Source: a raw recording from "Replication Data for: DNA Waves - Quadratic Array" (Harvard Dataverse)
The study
Cell-free polymer biophysics. Solutions of purified, stained DNA are pushed by pressure through a microfluidic channel with a square array of fixed micropillars (about 18 µm pitch). DNA length, concentration, buffer and pressure vary between recordings. There are no cells or enzymes, and single molecules are not resolved.

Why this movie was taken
It is one of many recordings made to see how DNA solutions behave in the array under different conditions; it was not chosen for what it shows and may be uneventful. Here: phage lambda DNA (48.5 kbp), 400 ng/µL, 5x TE with beta-mercaptoethanol (inferred 3%), nominal 200 mbar; when pressure was switched on or off is unknown. Widefield fluorescence, 10x, single panel, mid-array (inferred). Grey is DNA-bound dye (YOYO-1 per the paper); brightness roughly follows local DNA amount and illumination. Pillars (the dark lattice) and walls are dark. Flow direction along the channel is not recorded. About 1.60 µm/pixel (inferred). 225 consecutive raw frames, 21.0 ms apart, exposure 19 ms, 27.62 to 32.33 s of a 60 s recording; fluid can pass several pillars between frames. Fixed contrast, gamma 0.8; brightness is not comparable with other movies.

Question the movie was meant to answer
How is DNA fluorescence distributed across the array at this pressure, and does it change over time?

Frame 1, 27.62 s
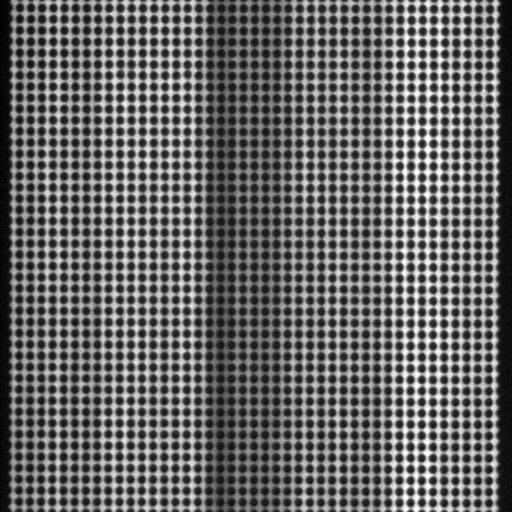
The system is a crowded solution of lambda DNA driven by pressure through a lattice of fixed pillars. Each 48.5 kbp molecule is a loose coil roughly a micrometre across at rest, with a contour of about 16 µm or more once dyed, close to the pillar pitch. At 400 ng/µL, about four times the overlap concentration estimated for this solution in related work [PMC10893274], the coils interpenetrate. Flow through the gaps can stretch them, and their recoil makes the fluid elastic as well as viscous. In other work, such solutions in square arrays form travelling DNA waves at high flow speed. The recording asks whether DNA distributes unevenly here, and whether that pattern changes.

The DNA is already uneven across the channel. A DNA-poor lane about seven pillar columns wide runs the length of the field and spans the midline, slightly off-centre. It has an abrupt edge on one flank and a gentler recovery over about three columns on the other, up to an intermediate level. A DNA-rich lane lies nearer the wall on the gentler side. The abrupt edge, only a column or two wide, argues against uneven illumination alone. The lanes run parallel to the walls, presumably along the flow, and no oblique wavefronts are obvious. In related work, such stripes at low flow speed were attributed to uneven sample concentration plus viscoelastic focusing in the inlet channels [PMC10893274], so these lanes may have formed upstream. One frame cannot show whether the DNA is moving.

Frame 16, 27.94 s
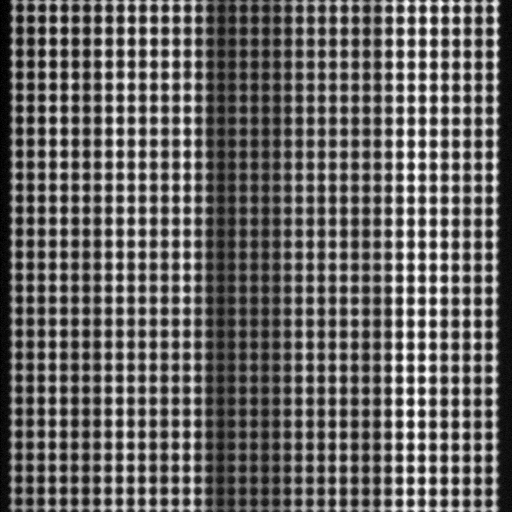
The solution is flowing along the pillar columns. Faint variations of about 3% in DNA signal slide along the gaps between columns, all in one direction, at about 0.6 mm/s, or three rows in every four frames. Over this third of a second the DNA therefore advances about eleven rows, a quarter of the field. The lane pattern itself does not move: the DNA-poor lane holds its width and position, its abrupt flank stays within the same column or two of pillars, and the DNA-rich lane remains near the wall. No DNA accumulates and no wave passes.

The lanes are thus a standing feature of moving fluid. Lanes that are nearly uniform along the flow hide their own transport, and only the faint unevenness carried within each gap reveals it. Diffusion cannot alter the lanes on this scale: a lambda coil typically diffuses less than about a micrometre in this time, and entanglement slows it further, so even the sharp edge would not blur.

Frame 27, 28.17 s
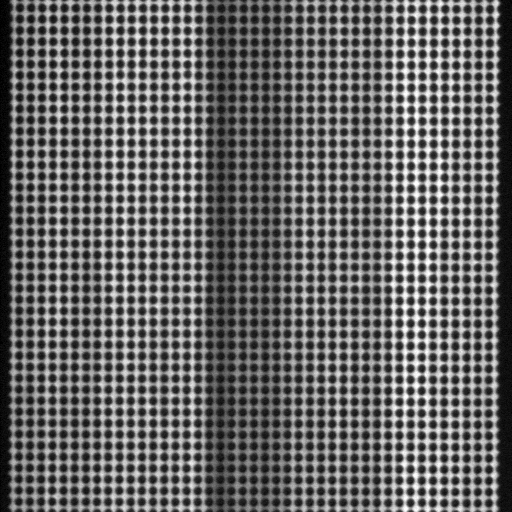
The solution keeps flowing at about 0.6 mm/s along the columns, while the cross-channel DNA distribution stays the same for another quarter of a second. The depleted lane neither widens nor fills in, its abrupt flank stays at the same pillar columns, and the rich lane stays near the wall, so there is no sign of DNA migrating between lanes or of a wave crossing the array.

Within the rich lane, the brightest stretches again differ modestly along its length, spanning several pillars. Coil diffusion is far too slow to rearrange material over such distances in this time, and the stretches move down the gaps, so they are slightly uneven solution being carried through standing lanes. Neighbouring streams of unequal DNA content might also differ in viscosity and elasticity, which could help keep them distinct, but that remains a guess.

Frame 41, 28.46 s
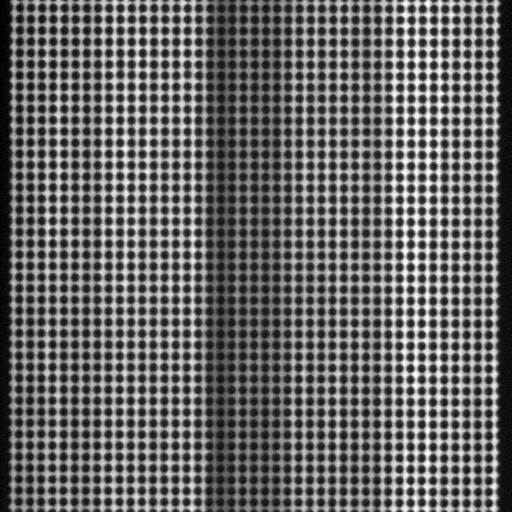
The DNA lanes persist while the solution flows through them at about 0.6 mm/s, with no net change in the cross-channel distribution. The depleted lane keeps both borders, and variations in the rich lane pass along the gaps, so I see no DNA accumulating and no wave crossing the array.

Between the two lanes, DNA content recovers from the depleted lane to a nearly level plateau, dips slightly, then steps up over two or three columns into the rich lane. DNA also forms narrow streaks in the gaps between adjacent pillar columns, and neighbouring gaps brighten and dim almost independently. If these are concentration differences, little DNA is being exchanged sideways. Coil diffusion across one 18 µm pitch should take minutes, and at this speed the solution crosses the field in about 1.3 s, so streaks in orderly flow would survive the passage. Strong sideways mixing, as in chaotic elastic flow, would probably blur them, so it seems unlikely here.

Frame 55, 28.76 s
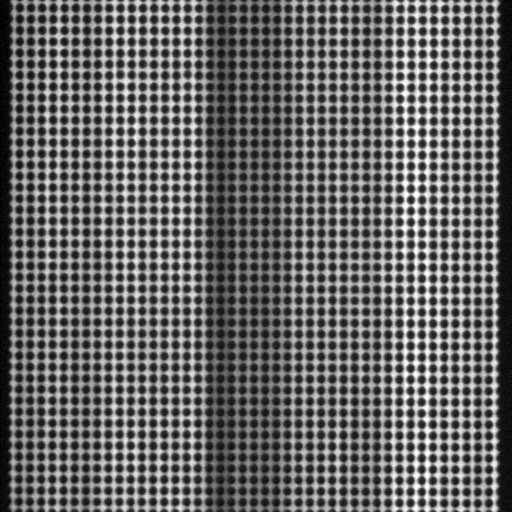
The DNA again keeps its cross-channel distribution under steady flow of about 0.6 mm/s: the depleted lane and its abrupt flank stay on the same pillar columns, and the rich lane keeps its inner border. I see no net accumulation and no wave crossing the array.

Within the rich lane, the brightest DNA is at times spread over several neighbouring gaps and at times concentrated in one or two, with no lasting trend. The surrounding lanes do not change in step, so lamp flicker is an unlikely cause. Each gap carries its own succession of slightly richer and poorer stretches a few rows long, and these slide past the pillars with the flow. Where rich stretches happen to lie side by side the lane looks broadly bright, and where they do not, one or two gaps stand out. The changes therefore need no sideways movement of DNA, though slight wandering of the streams is not excluded.

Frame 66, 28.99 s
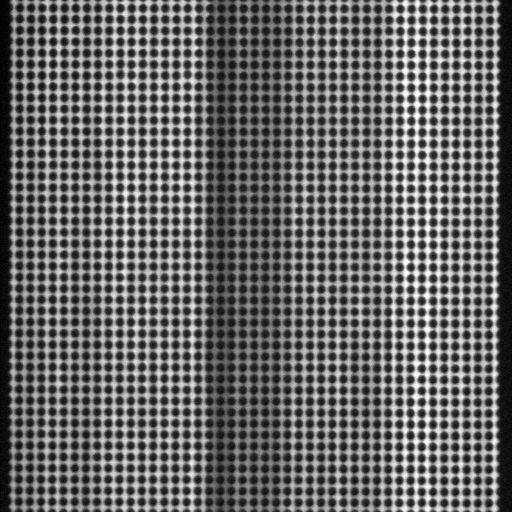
The DNA keeps its cross-channel distribution for another quarter second as flow continues. The depleted lane and the rich lane stay on the same pillar columns, with no net accumulation and no wave crossing the array. Inside the rich lane, the brightest stretches again differ from gap to gap and pass along the gaps, so this is the same carried unevenness as before rather than a new event.

The depleted lane is itself uneven: DNA is scarcest in the two gaps beside the abrupt flank, with under half the signal of the richer side, then steps up to a level about a third higher across the rest of the lane. The poorest solution therefore lies next to much richer solution. Diffusion alone would make a border more gradual on both sides over minutes, so this asymmetry suggests that the border formed recently or is maintained by the flow, perhaps where neighbouring streams were drawn together upstream. That origin is a guess.

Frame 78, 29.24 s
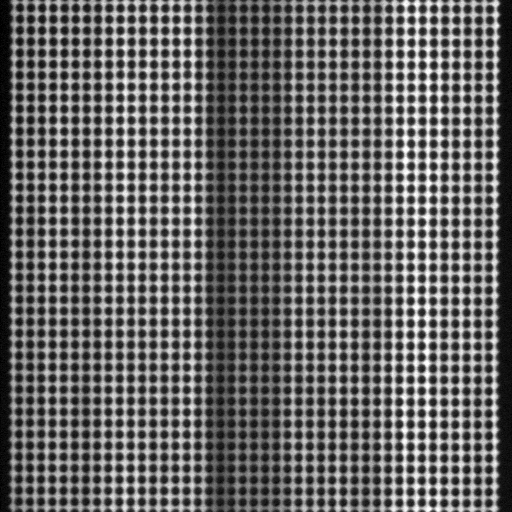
The DNA keeps its cross-channel distribution through this quarter second. The depleted lane stays on the same pillar columns, with its poorest solution still beside the abrupt flank, and I see no net accumulation and no wave crossing the array.

Within the rich lane, the brightest DNA occupies different gaps at different distances along the channel, as expected when each gap carries its own uneven stream. These differences are small and move on with the flow, so they mark no new event.

The lanes have now lasted about 1.6 s. At about 0.63 mm/s the fluid crosses the 46 or so pillar rows in view in about 1.3 s, so the DNA first seen has by now been replaced by solution arriving from upstream. The lanes are therefore a standing feature fed from upstream, not one parcel passing through.

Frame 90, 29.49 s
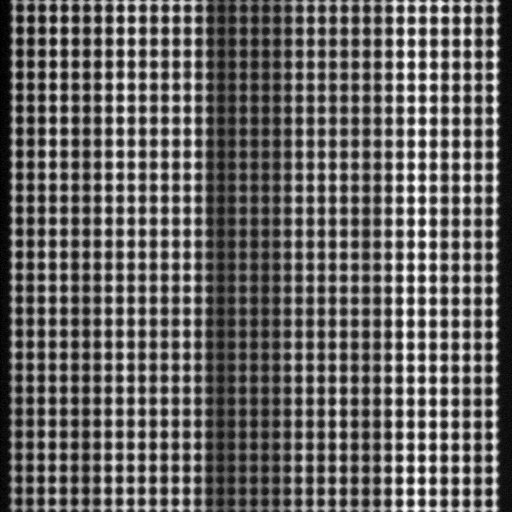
The DNA keeps its cross-channel distribution for another quarter second of flow. The depleted lane holds both borders, with the poorest solution still beside the abrupt flank, and there is no net accumulation and no wave crossing the array. In every lane, slightly richer and poorer stretches keep passing along the gaps, no more strongly than before.

The abrupt border stays within about one column along all the pillar rows in view, roughly 0.8 mm. Neighbouring streams must therefore run nearly parallel to the pillar columns with little net sideways displacement. That fits inertia-free flow aligned with a square lattice, where each stream largely stays in its own gap. A strong elastic instability that threw fluid across columns should bend or blur this border. The DNA variations are also about as strong, relative to the local signal, in the poor lane as in the rich one, so they do not mark a patch of unstable flow near the wall.

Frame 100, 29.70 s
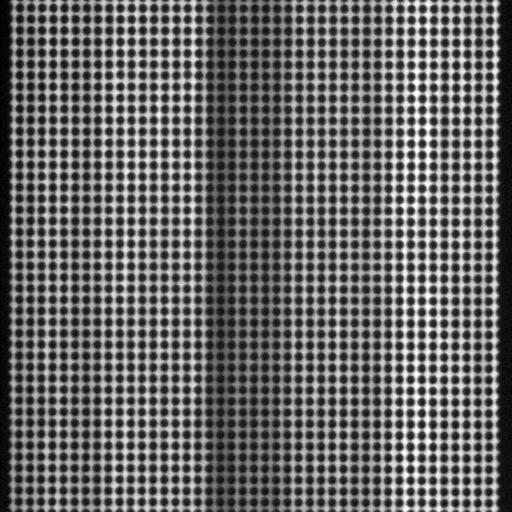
The DNA keeps its cross-channel distribution for another fifth of a second of flow. The depleted lane holds both borders, and there is no net accumulation and no wave crossing the array. In the rich lane, as elsewhere, the brighter stretches pass along the gaps within the range seen before.

The timing of these changes bears on their cause. At one place, the signal varies over about a tenth of a second, which is the time a stretch a few rows long takes to pass at about 0.63 mm/s. Transport alone therefore explains the flicker. DNA rearranging on the spot should be slower: a relaxation time of 1.43 s is reported for this kind of solution [PMC10893274], so a coil passes about fifty pillars before it relaxes. Elastic stress should thus build up strongly along the path, yet the flow stays orderly.

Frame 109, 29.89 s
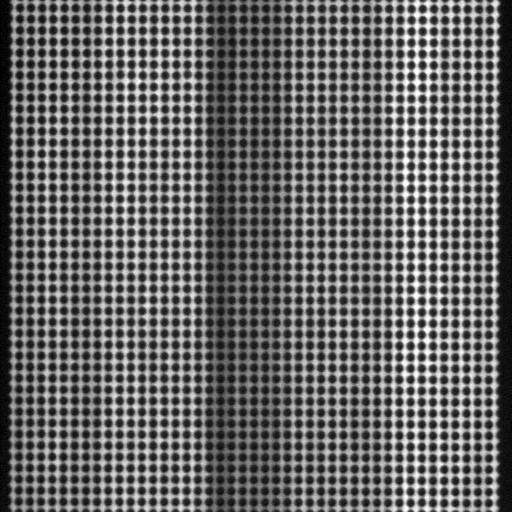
The DNA keeps its cross-channel distribution for another fifth of a second. The depleted lane stays on the same pillar columns, with its poorest solution still beside the abrupt flank, and there is no net accumulation and no wave crossing the array. The uneven stretches in each gap keep moving in the same direction at about 0.6 mm/s, without a lasting trend.

The lanes have now lasted about 2.3 s with no measurable overall dimming. Dye on resting DNA would be exposed to the excitation light continuously and could bleach, whereas this flow replaces the DNA in view about every 1.3 s with fresh stained molecules. Steady brightness therefore fits renewal, but only weakly: beta-mercaptoethanol is commonly added to limit light damage to dyed DNA, and a few seconds at this illumination may cause little loss anyway. The case for flow rests on the moving stretches, not on the lack of bleaching.

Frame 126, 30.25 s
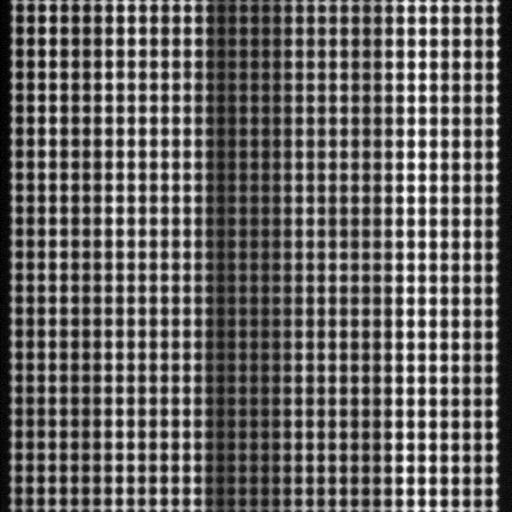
The DNA keeps its cross-channel distribution for another third of a second. The depleted lane stays on the same pillar columns, and there is no net accumulation and no wave crossing the array. The brighter and dimmer stretches in each gap keep passing along the flow, with no lasting trend.

The notes so far have read the lanes as differences in DNA amount, but the signal comes from bound dye. YOYO-1 stains DNA unevenly and can equilibrate between molecules extremely slowly, though faster in saltier buffer [PMC3799460], so an entangled solution not fully mixed after staining could contain streams with equal DNA but unequal dye. The flow speed offers a hint: the poor and rich lanes move equally fast within about a tenth, near 0.65 mm/s. Under a shared pressure gradient, a stream with half the DNA might be expected to run thinner and faster. Either the dye differs more than the DNA, or these strongly sheared solutions thin until their viscosities are similar. "DNA-poor" and "DNA-rich" remain the simplest reading rather than a proven one.

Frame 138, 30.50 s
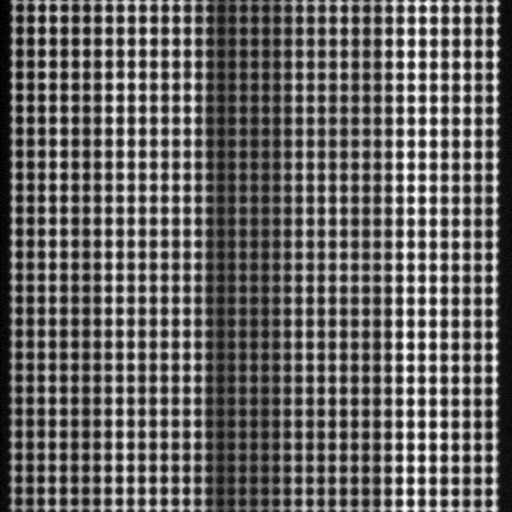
The DNA keeps its cross-channel distribution for another quarter second of flow. The depleted lane stays on the same pillar columns with its poorest solution beside the abrupt flank, and there is no net accumulation and no wave crossing the array. In all lanes, DNA brightness again varies slightly among neighbouring gaps as uneven solution passes.

The abrupt flank is the most sensitive place to detect sideways motion, because DNA signal changes most steeply there: a shift of even one column would visibly brighten or darken a whole line of gaps. It stays put to within about a micrometre over this interval, so the streams are not swaying together across the channel. The fluctuations are instead local to each gap and travel along it, in one direction, at about 0.6 mm/s. They are uneven solution carried within separate streams rather than a collective sideways motion.

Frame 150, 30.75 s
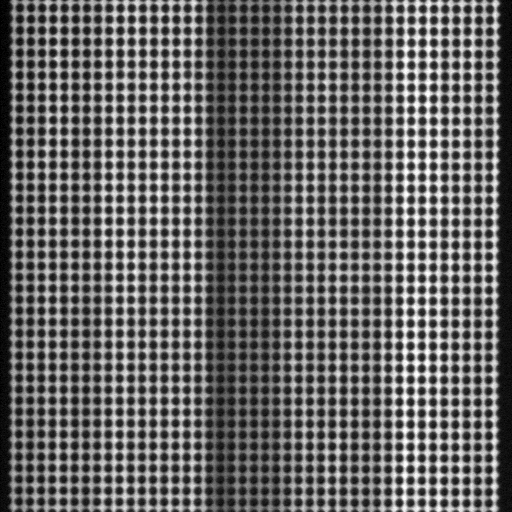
The DNA keeps its cross-channel distribution for another quarter second of flow. The depleted lane stays on the same pillar columns with its abrupt flank in place, and there is no net accumulation and no wave crossing the array. In the rich lane, the brighter stretches again differ among neighbouring gaps and pass along them, without a lasting trend.

At about 0.63 mm/s, the 19 ms exposure smears steadily moving DNA over some 12 µm, two-thirds of a pitch. Clumps or stretched bundles shorter than that would be blurred, so the smooth lanes do not prove that the DNA is uniform on the pillar scale. The unevenness that survives is longer, with correlated stretches of a few rows in each gap. Differences across the lanes are unaffected, because streams parallel to the columns smear only along themselves.

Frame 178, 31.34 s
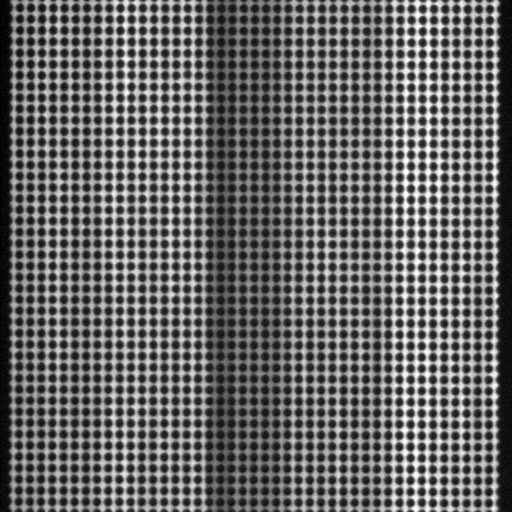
The solution keeps flowing at about 0.65 mm/s, and over this longer interval of about 0.6 s the DNA lanes stay on the same pillar columns, with no wave crossing the array. One small change is not flicker: the gap at the abrupt flank gains about 3% in DNA signal along the length of the field, as if the border had moved roughly a micrometre into the depleted lane. The neighbouring richer gaps do not gain with it, so this looks like a slight sideways adjustment of the streams arriving from upstream rather than a general brightening.

Just outside the rich lane, one gap is about 7% poorer than its outer neighbour, and this shallow dip has stood there throughout. Poorer solution thus sits beside the rich lane as it does at the abrupt flank. Because the dip neither deepens nor fills while the fluid in view is replaced several times, it is probably a thin poor stream carried in from upstream, not DNA being drawn locally into the rich lane.

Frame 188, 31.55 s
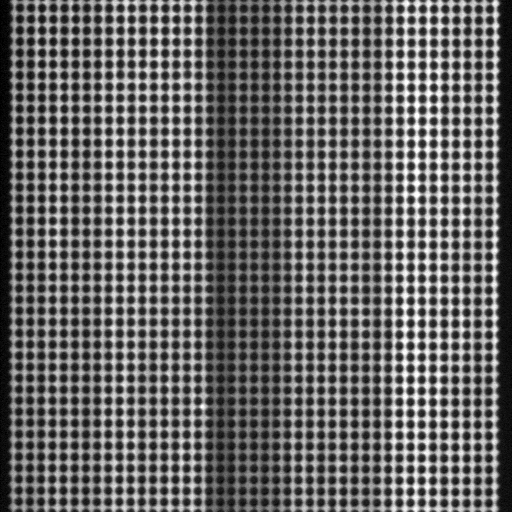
A compact DNA clump or stained particle enters the upstream end of the field at about 31.38 s and is carried along the gap at the richer edge of the abrupt flank. By the current frame it has passed nine rows at about one row per frame, 0.9 to 1.0 mm/s, in the same direction as the faint stretches in every gap. It outruns their average of about 0.63 mm/s, as expected if it rides near mid-depth, where pressure-driven flow is fastest, while the widefield signal averages the slower fluid near the floor and roof. In the brighter frames it appears as a spot in the open pores rather than a streak, so it probably lingers there and hurries through the constrictions; it is not trapped.

The lanes themselves are unchanged. The depleted lane and its abrupt flank stay on the same pillar columns, the rich lane and the shallow dip beside it persist, and no wave crosses the array.

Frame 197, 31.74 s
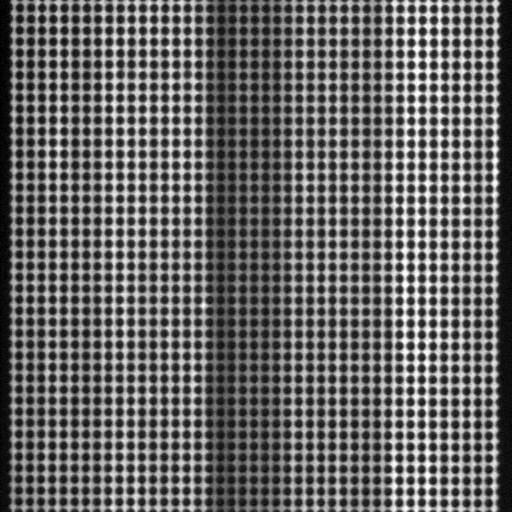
The compact DNA clump or stained particle keeps travelling along the gap at the abrupt flank. It passes nine more rows in nine frames, about 0.86 mm/s, and can be followed frame by frame, so this is one object carried by the flow. It fades and brightens on the way: it is brightest when it sits in an open pore and faint in frames that catch it elsewhere in its cycle. It does not cross columns, which supports streams that stay in their own gaps.

Solution moving with the particle would cross the field in about a second, and the slower depth-averaged fluid in about 1.3 s, so the standing lanes have been refilled about three times by now. The weaker variations in the other gaps move the same way, which shows that the whole array is flowing and not only this stream. The lanes themselves are unchanged.

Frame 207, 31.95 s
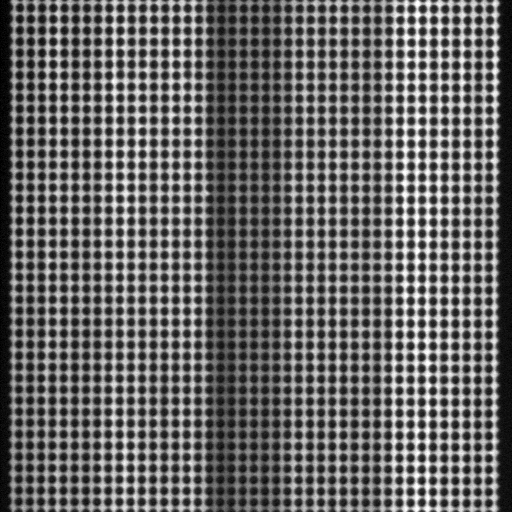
The DNA keeps its cross-channel distribution: the depleted lane and its abrupt flank stay on the same pillar columns, and the rich lane keeps its inner border. In every lane, slightly uneven solution passes along the gaps as before, with no wave crossing.

The compact clump or particle beside the abrupt flank continues for another ten rows in ten frames, about 0.9 mm/s. It is faint in the current frame but clear just before and just after it. It has also shifted a few micrometres toward the poor-lane side while staying in the same gap, and it is now brightest in the pores between successive pillars. A compact image is not in conflict with this speed. Each exposure covers almost one full pillar-to-pillar step, so a particle that lingers in the slower pore and darts through the constriction leaves a spot at the pore and only a weak trace between. Its track reports speed only at its own depth, since pressure-driven fluid moves more slowly near the floor, roof and pillars.

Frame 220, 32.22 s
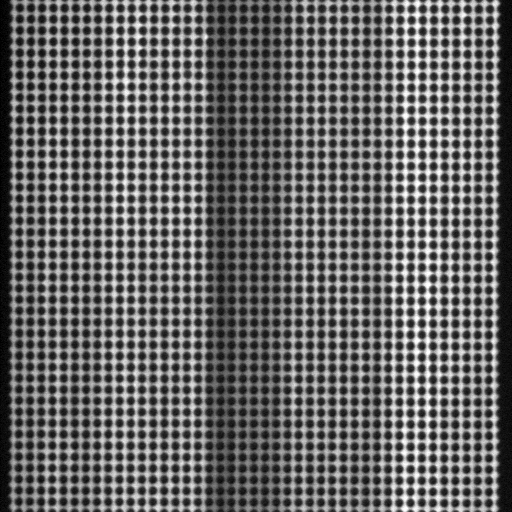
The compact clump or particle keeps moving down the gap at the richer edge of the abrupt flank, passing about fourteen rows in the 13 frames of this interval, about 0.9 mm/s. It fades for several frames around 32.0 to 32.1 s, then reappears where steady travel would place it, so it is very probably the same object. Brightest in the pores and faint between, it again fits motion that slows in open spaces and hurries through constrictions.

The DNA lanes hold their columns, but the border beside this particle has changed slightly over the recording. The gap at the abrupt flank now carries about 8% more signal than at the start, even leaving the particle out, equivalent to the border moving about 3 µm into the depleted lane. That is far less than one pitch and shows no oscillation, so it looks like a slow readjustment of neighbouring streams rather than a wave. Between the abrupt flank and the nearer wall, DNA also forms faint streaks that pass along individual gaps, like those elsewhere in the channel.

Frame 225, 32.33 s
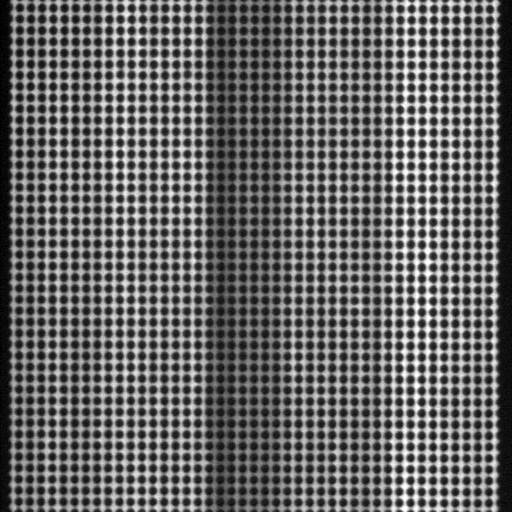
The compact DNA clump or stained particle advances about one row per frame over the next three frames and leaves through the downstream end of the field. Its passage, from entry at 31.38 s to exit near 32.28 s, covers some 45 rows in 0.90 s along a single gap, a mean of about 0.9 mm/s. The faint stretches in all the other gaps move the same way at about 0.63 mm/s on average over depth, so the whole width of the array is flowing.

The DNA lanes do not visibly change in this last tenth of a second. At these speeds the DNA in view was replaced about four to five times in the 4.7 s recorded, so the uneven distribution is a standing one, fed from upstream with little exchange between columns. No travelling wave appeared. Speeds in the poor and rich lanes were alike, so the lanes are not fast and slow channels, but the frames do not show how they formed.

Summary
Pressure drives a crowded, probably entangled solution of dyed lambda DNA through a square pillar array. The coils can stretch in the gaps and recoil, making the fluid elastic as well as viscous. From 27.62 to 32.33 s the solution flowed steadily along the pillar columns in one direction. Faint variations of about 3%, carried within each gap, moved at about 0.63 mm/s in every lane, and a compact clump or stained particle crossed the whole field along one gap between 31.38 and 32.28 s at about 0.9 mm/s, probably near mid-depth. The DNA signal meanwhile stayed in lanes parallel to the walls. A poor lane about seven pillar columns wide spanned the midline, with an abrupt border on one flank and a gentler recovery on the other, and a rich lane lay nearer the wall on the gentler side. These borders held their columns while the fluid in view was replaced about four times, so the lanes are fed from upstream with little exchange between columns. Where they formed is not shown; similar stripes were elsewhere attributed to uneven sample and viscoelastic focusing in the inlets [PMC10893274].

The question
The DNA fluorescence is uneven across the channel and nearly uniform along it. The two poorest gaps have under half the signal of the richer solution beside them. The lanes keep their positions throughout, with no travelling wave or net accumulation. Two changes occur within them: small, short-lived variations that pass with the flow, and a slow gain of about 8% in the gap at the abrupt flank, equal to a border shift of about 3 µm. The movie answers this clearly for these 4.7 s and this field: the frames at 27.62, 28.99, 29.89, 31.55 and 32.33 s show the same borders. It answers only partly for this pressure, because the actual pressure is unconfirmed and slower changes could be missed. Companion recordings give context, though one of each cannot establish pressure dependence. At 150 mbar similar lanes move at about 0.4 mm/s. At 400 mbar the channel is nearly even across and fluctuates more, and at 2000 mbar oblique waves cross it. The even 400 mbar profile makes uneven illumination an unlikely cause of the lanes, but uneven dye loading remains possible.

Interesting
First, the poor lane is asymmetric, with its scarcest signal against the abrupt flank, yet poor and rich lanes flow equally fast within about 10%. Half the DNA might be expected to mean lower viscosity and faster flow. Either dye differs more than DNA, or shear thinning evens out the viscosities. The asymmetry is certain and the equal speed fairly so; the cause is not. Imaging the inlet, remixing the sample, reversing flow and adding a second DNA stain would separate these.

Second, no wave appeared although elasticity should matter. With a reported relaxation time of 1.43 s [PMC10893274], coils pass about 50 pillars before relaxing, a Deborah number of about 50 on the pitch. Waves in arrays of triangular pillars began near 100 or above [PMC10603618], so this flow may simply be below threshold. My confidence is moderate, because definitions and geometry differ. Slow pressure steps with measured flow rates would test it.

Third, the variations in neighbouring gaps are almost independent and travel with the flow, so each gap carries its own uneven stream. I am confident that they travel, less sure whether they reflect uneven DNA or dye. Recording the inlet, with a uniform dye solution as the noise control, would test where they arise.

